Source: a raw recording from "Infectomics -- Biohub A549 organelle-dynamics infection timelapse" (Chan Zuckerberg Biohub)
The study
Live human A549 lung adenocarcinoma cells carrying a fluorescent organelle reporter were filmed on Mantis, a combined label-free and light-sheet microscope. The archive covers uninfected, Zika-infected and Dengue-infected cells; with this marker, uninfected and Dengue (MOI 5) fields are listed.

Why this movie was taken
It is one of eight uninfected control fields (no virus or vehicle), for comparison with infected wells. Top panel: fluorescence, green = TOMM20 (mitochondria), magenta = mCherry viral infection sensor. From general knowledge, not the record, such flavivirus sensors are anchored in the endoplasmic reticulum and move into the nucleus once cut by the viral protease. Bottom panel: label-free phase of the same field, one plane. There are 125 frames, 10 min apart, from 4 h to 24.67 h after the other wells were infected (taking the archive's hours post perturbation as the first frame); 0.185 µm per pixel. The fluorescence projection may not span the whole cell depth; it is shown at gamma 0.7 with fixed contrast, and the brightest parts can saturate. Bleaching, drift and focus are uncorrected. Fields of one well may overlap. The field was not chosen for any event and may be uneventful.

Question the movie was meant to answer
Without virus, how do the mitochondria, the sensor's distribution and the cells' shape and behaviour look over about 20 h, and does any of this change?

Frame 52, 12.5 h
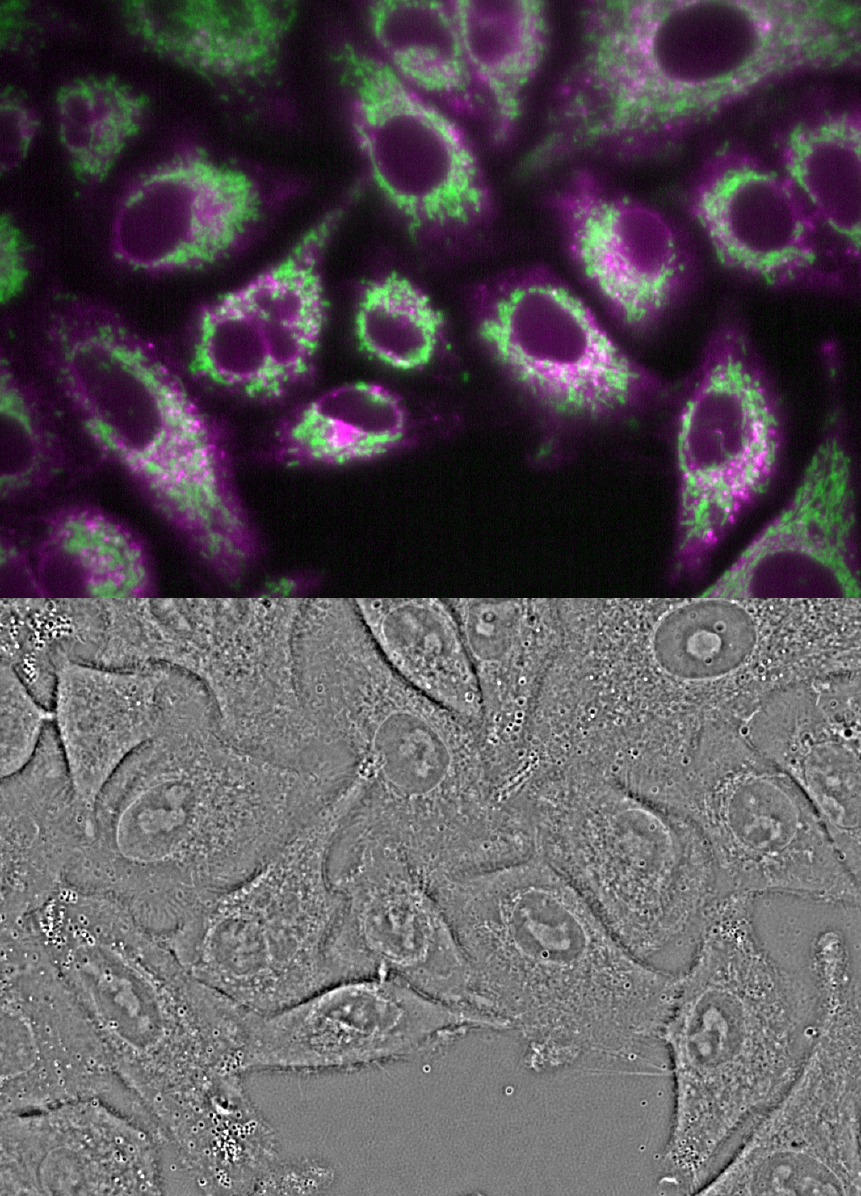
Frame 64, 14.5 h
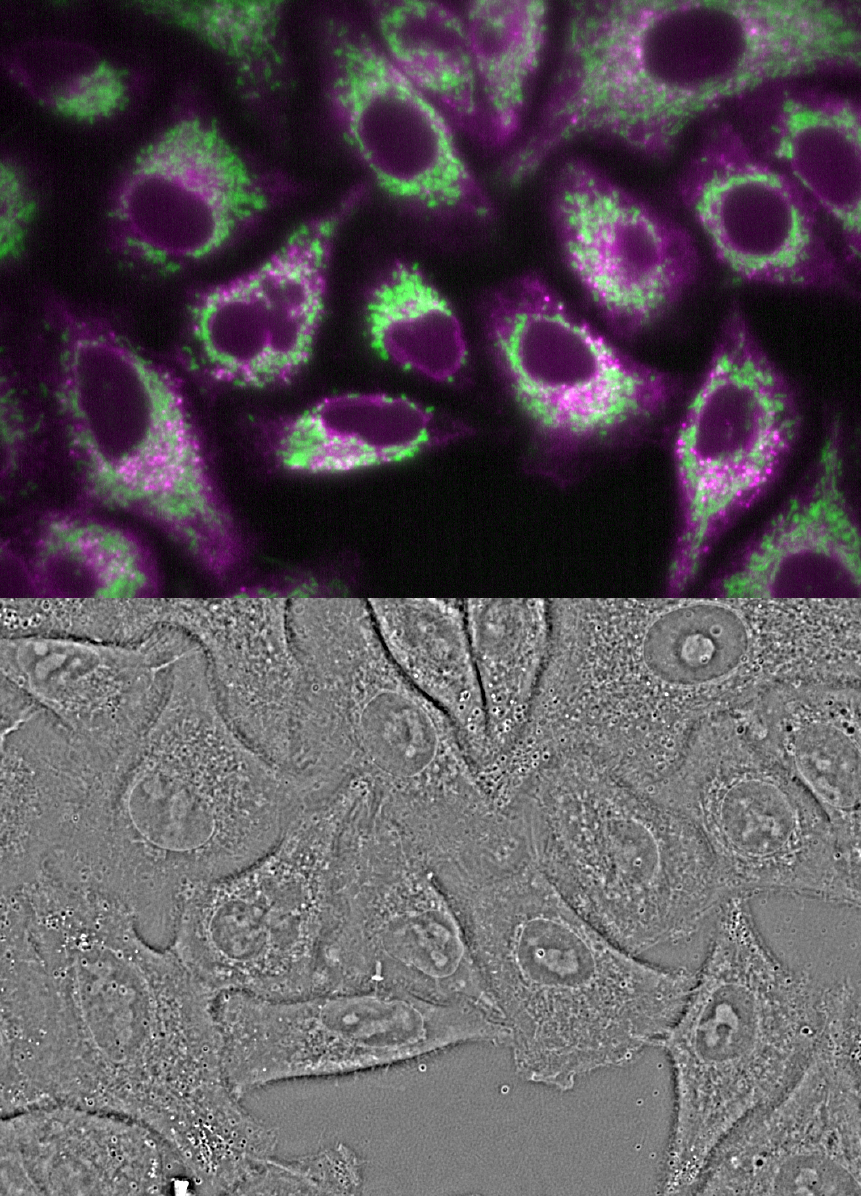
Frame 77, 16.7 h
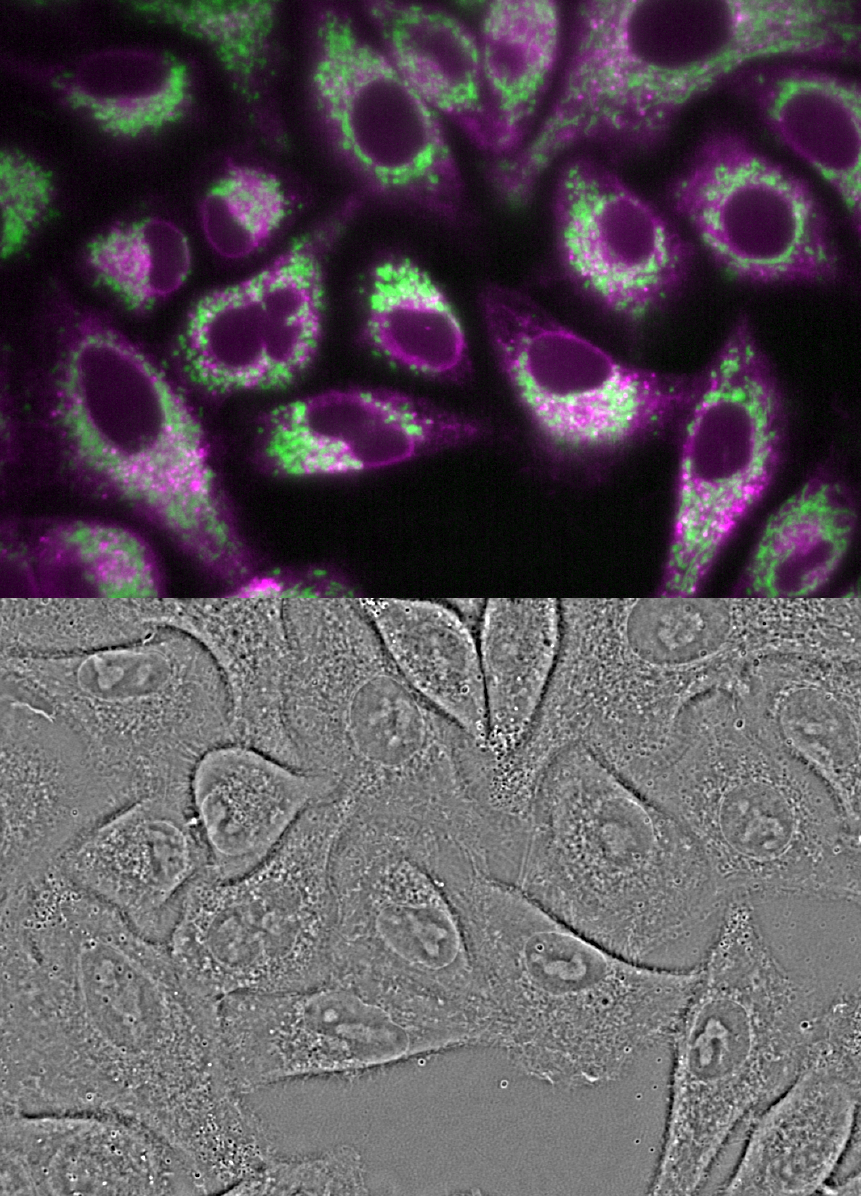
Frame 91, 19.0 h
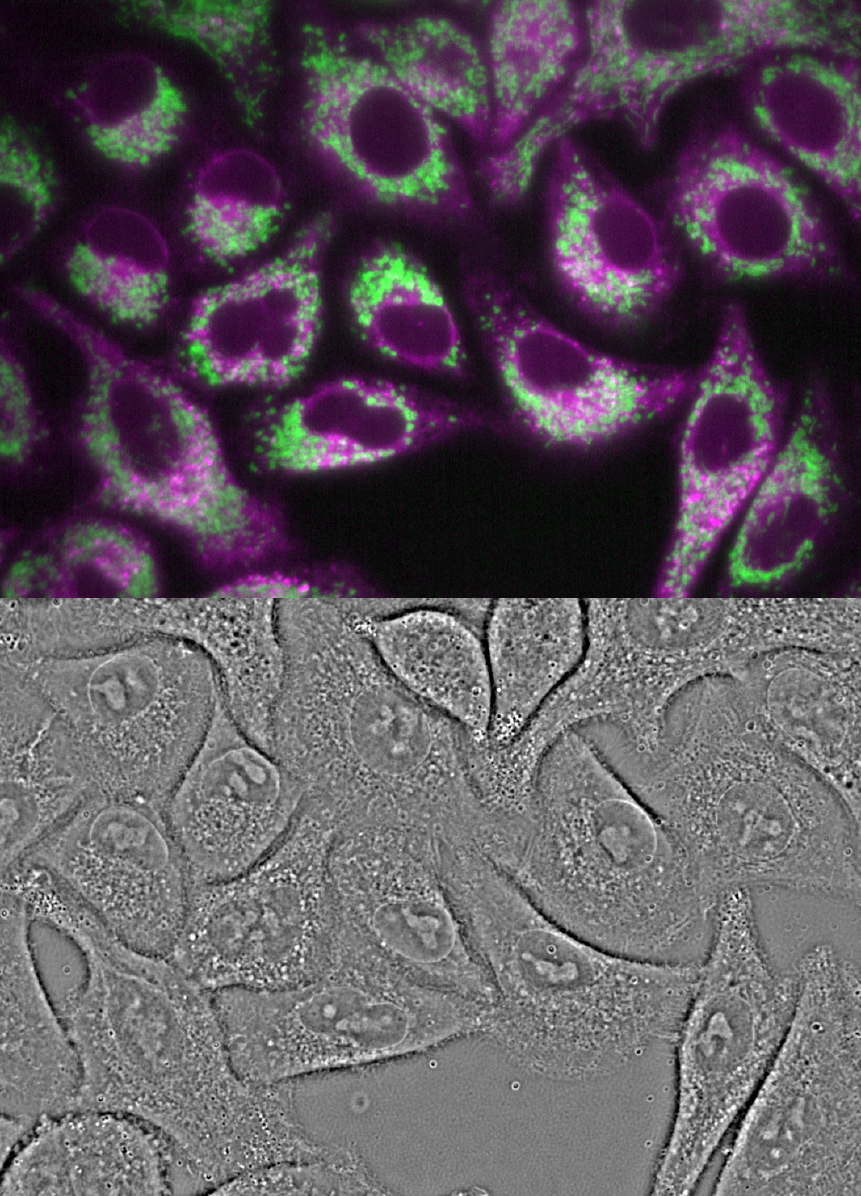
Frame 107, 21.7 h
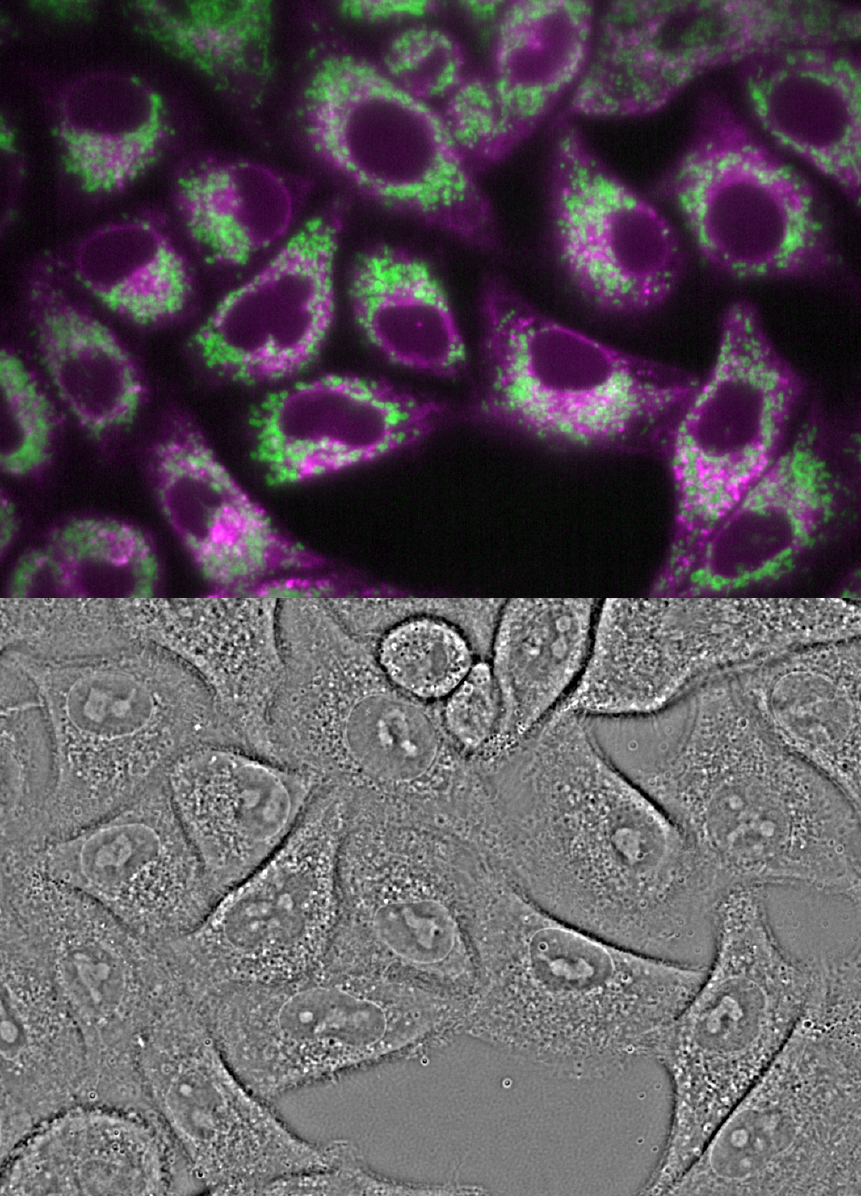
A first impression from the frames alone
TOMM20-labelled mitochondria change from tubules to short grains and small rings in uninfected cells. Seen: thread-like mitochondria at 5-9 h give way to grains, and by about 20-24.7 h some appear as hollow rings, in many cells including ones that did not just divide. Known: fission, swelling and stress can produce round or ring-shaped mitochondria, and an outer-membrane label shows them as hollow profiles. Inference: crowding, medium depletion or repeated light exposure could drive it. It is a control drift that could be credited to virus in the infected wells.

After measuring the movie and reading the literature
Mitochondria shorten into grains during uninfected control filming
In five of five films of uninfected human lung cancer cells (two wells), the thread-like mitochondria on average slowly became shorter and grainier over about 17-20 hours, for a reason not tested here, so their shape at late times should not be credited to infection without matched controls.

First, what could not be shown. No test here isolates the cause: that needs unlit, medium-matched wells. The one light test that could be run, edge against centre of the field, gave no support for light. A rise in rings with time was not established either, because my detectors missed visible rings or marked network meshes.

What is there is a change from threads to grains. At 5-8 h the mitochondria of these uninfected A549 cells are threads; from about 12 h many are rods and grains, and late on some grains look hollow. In the main movie the ridge index falls from 0.837 to 0.816 and median aspect ratio from 1.91 to 1.72, and round spots rise from about a quarter to a third. Blur of 1.2 px would give about half of the index fall, but with a loss of sharpness that is not seen; dimming has no effect.

The same direction is seen in five of five uninfected fields opened, from two wells, including two B1 fields whose cells appear to lack the sensor. Cells were not counted. The single Dengue field also declines, more slowly, so the change is not absent there and nothing follows about virus.

Several measurements were flat. Piece length barely moved. Apparent width rose by one step only at the end, and that value also occurs in early B1 frames, so swelling is not shown. A cell with no division noticed turned granular by eye, but its index fell only after frame 85. Daughters of one early division regrew threads and those of two later divisions did not by eye, with little difference in the index.

Projection could contribute: taller cells or tubules seen end-on would look like dots, and raw stacks are not available. I give this about 10%. Crowding alone is disfavoured, since a fairly sparse field has the steepest decline, although the sparsest has the shallowest. Two late-arriving cells are more tubular than residents, which hints at light dose, but two spread cells are too few. Light and ageing medium remain equally likely.

The nearest known result that I opened, PMC8161535, reports round, hollow mitochondria after illumination, faster and with dyes; uncoupling gives similar shapes (PMC5762872). What is left as new is only that these controls drift. As Dengue is reported to impair mitochondrial fusion in A549 (PMC4696832), late shapes in this archive need time- and dose-matched controls.

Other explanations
1) Crowding alone: about 10%. Fairly sparse B3_001000 (green area 0.26 to 0.37) has the steepest slope (-0.018 per 10 h), dense B1_001001 (0.61 to 0.71) -0.014; against this, the sparsest field B3_001001 has the smallest control slope (-0.008), and density rises in every control. 2) Medium depletion, acidification or temperature/CO2 drift: not excluded, fits as well as light. 3) Post-mitotic fragmentation or more small daughter cells: contributes; against it as the whole cause is one cell with no division noticed. 4) Focus, blur or bleaching: about 5%. 5) Projection geometry: about 10%; cells growing taller or tubules turning end-on would look like dots, and the projection may not span the cell. Frames cannot exclude it, though flat peripheral mitochondria in sparse fields also shorten by eye. 6) Membrane-potential loss, giving cup shapes that look like rings (PMC5762872): untested. 7) TOMM20-tag expression: untested. 8) Population turnover: whole-field indices mix resident and arriving cells; in B3_001001 arrivals partly hide a resident fall of 0.864 to 0.852.

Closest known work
Nearest: PMC8161535 (opened at passages): illumination swells mitochondria until they are round and hollow; same end shape, but within hundreds of super-resolution frames, with dyes, and swelling leads, whereas here shortening leads over 20 h with a protein label and light was not varied. PMC5762872 (opened at passages): uncoupler turns tubules into ring-looking globules within 10 min, fission-independent, mostly indented spheroids; drug-induced and much faster. PMC11853634 (opened at passages): light-induced pearl-necklace mitochondria with red dyes in fibroblasts; different shape. PMC11567556 (opened at passages): low light changes mitochondrial and redox gene expression in organoids; no shape. PMC4696832 (opened at passages): Dengue protease cleaves mitofusins in A549 and short mitochondria follow; shows the confounding risk. PMC5320486 (abstract only): oxidative stress gives spherical mitochondria through Drp1. Left as new: only that such a drift occurs in these uninfected A549 TOMM20 controls.

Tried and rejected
Four ring detectors: one passed a synthetic test (864 of 864 rings, no disks or tubes) but marked meshes in real frames and showed no rise; two found almost none of the visible rings; none is evidence of absence or increase. Median piece length: insensitive. Spot half-radius: fixed by filter scale. Brightness tiles: no useful late relation. Edge-versus-centre light test: no support for light. Frames with missing green in B3_001000 cannot serve as a dark control, since unrecorded need not mean unlit.

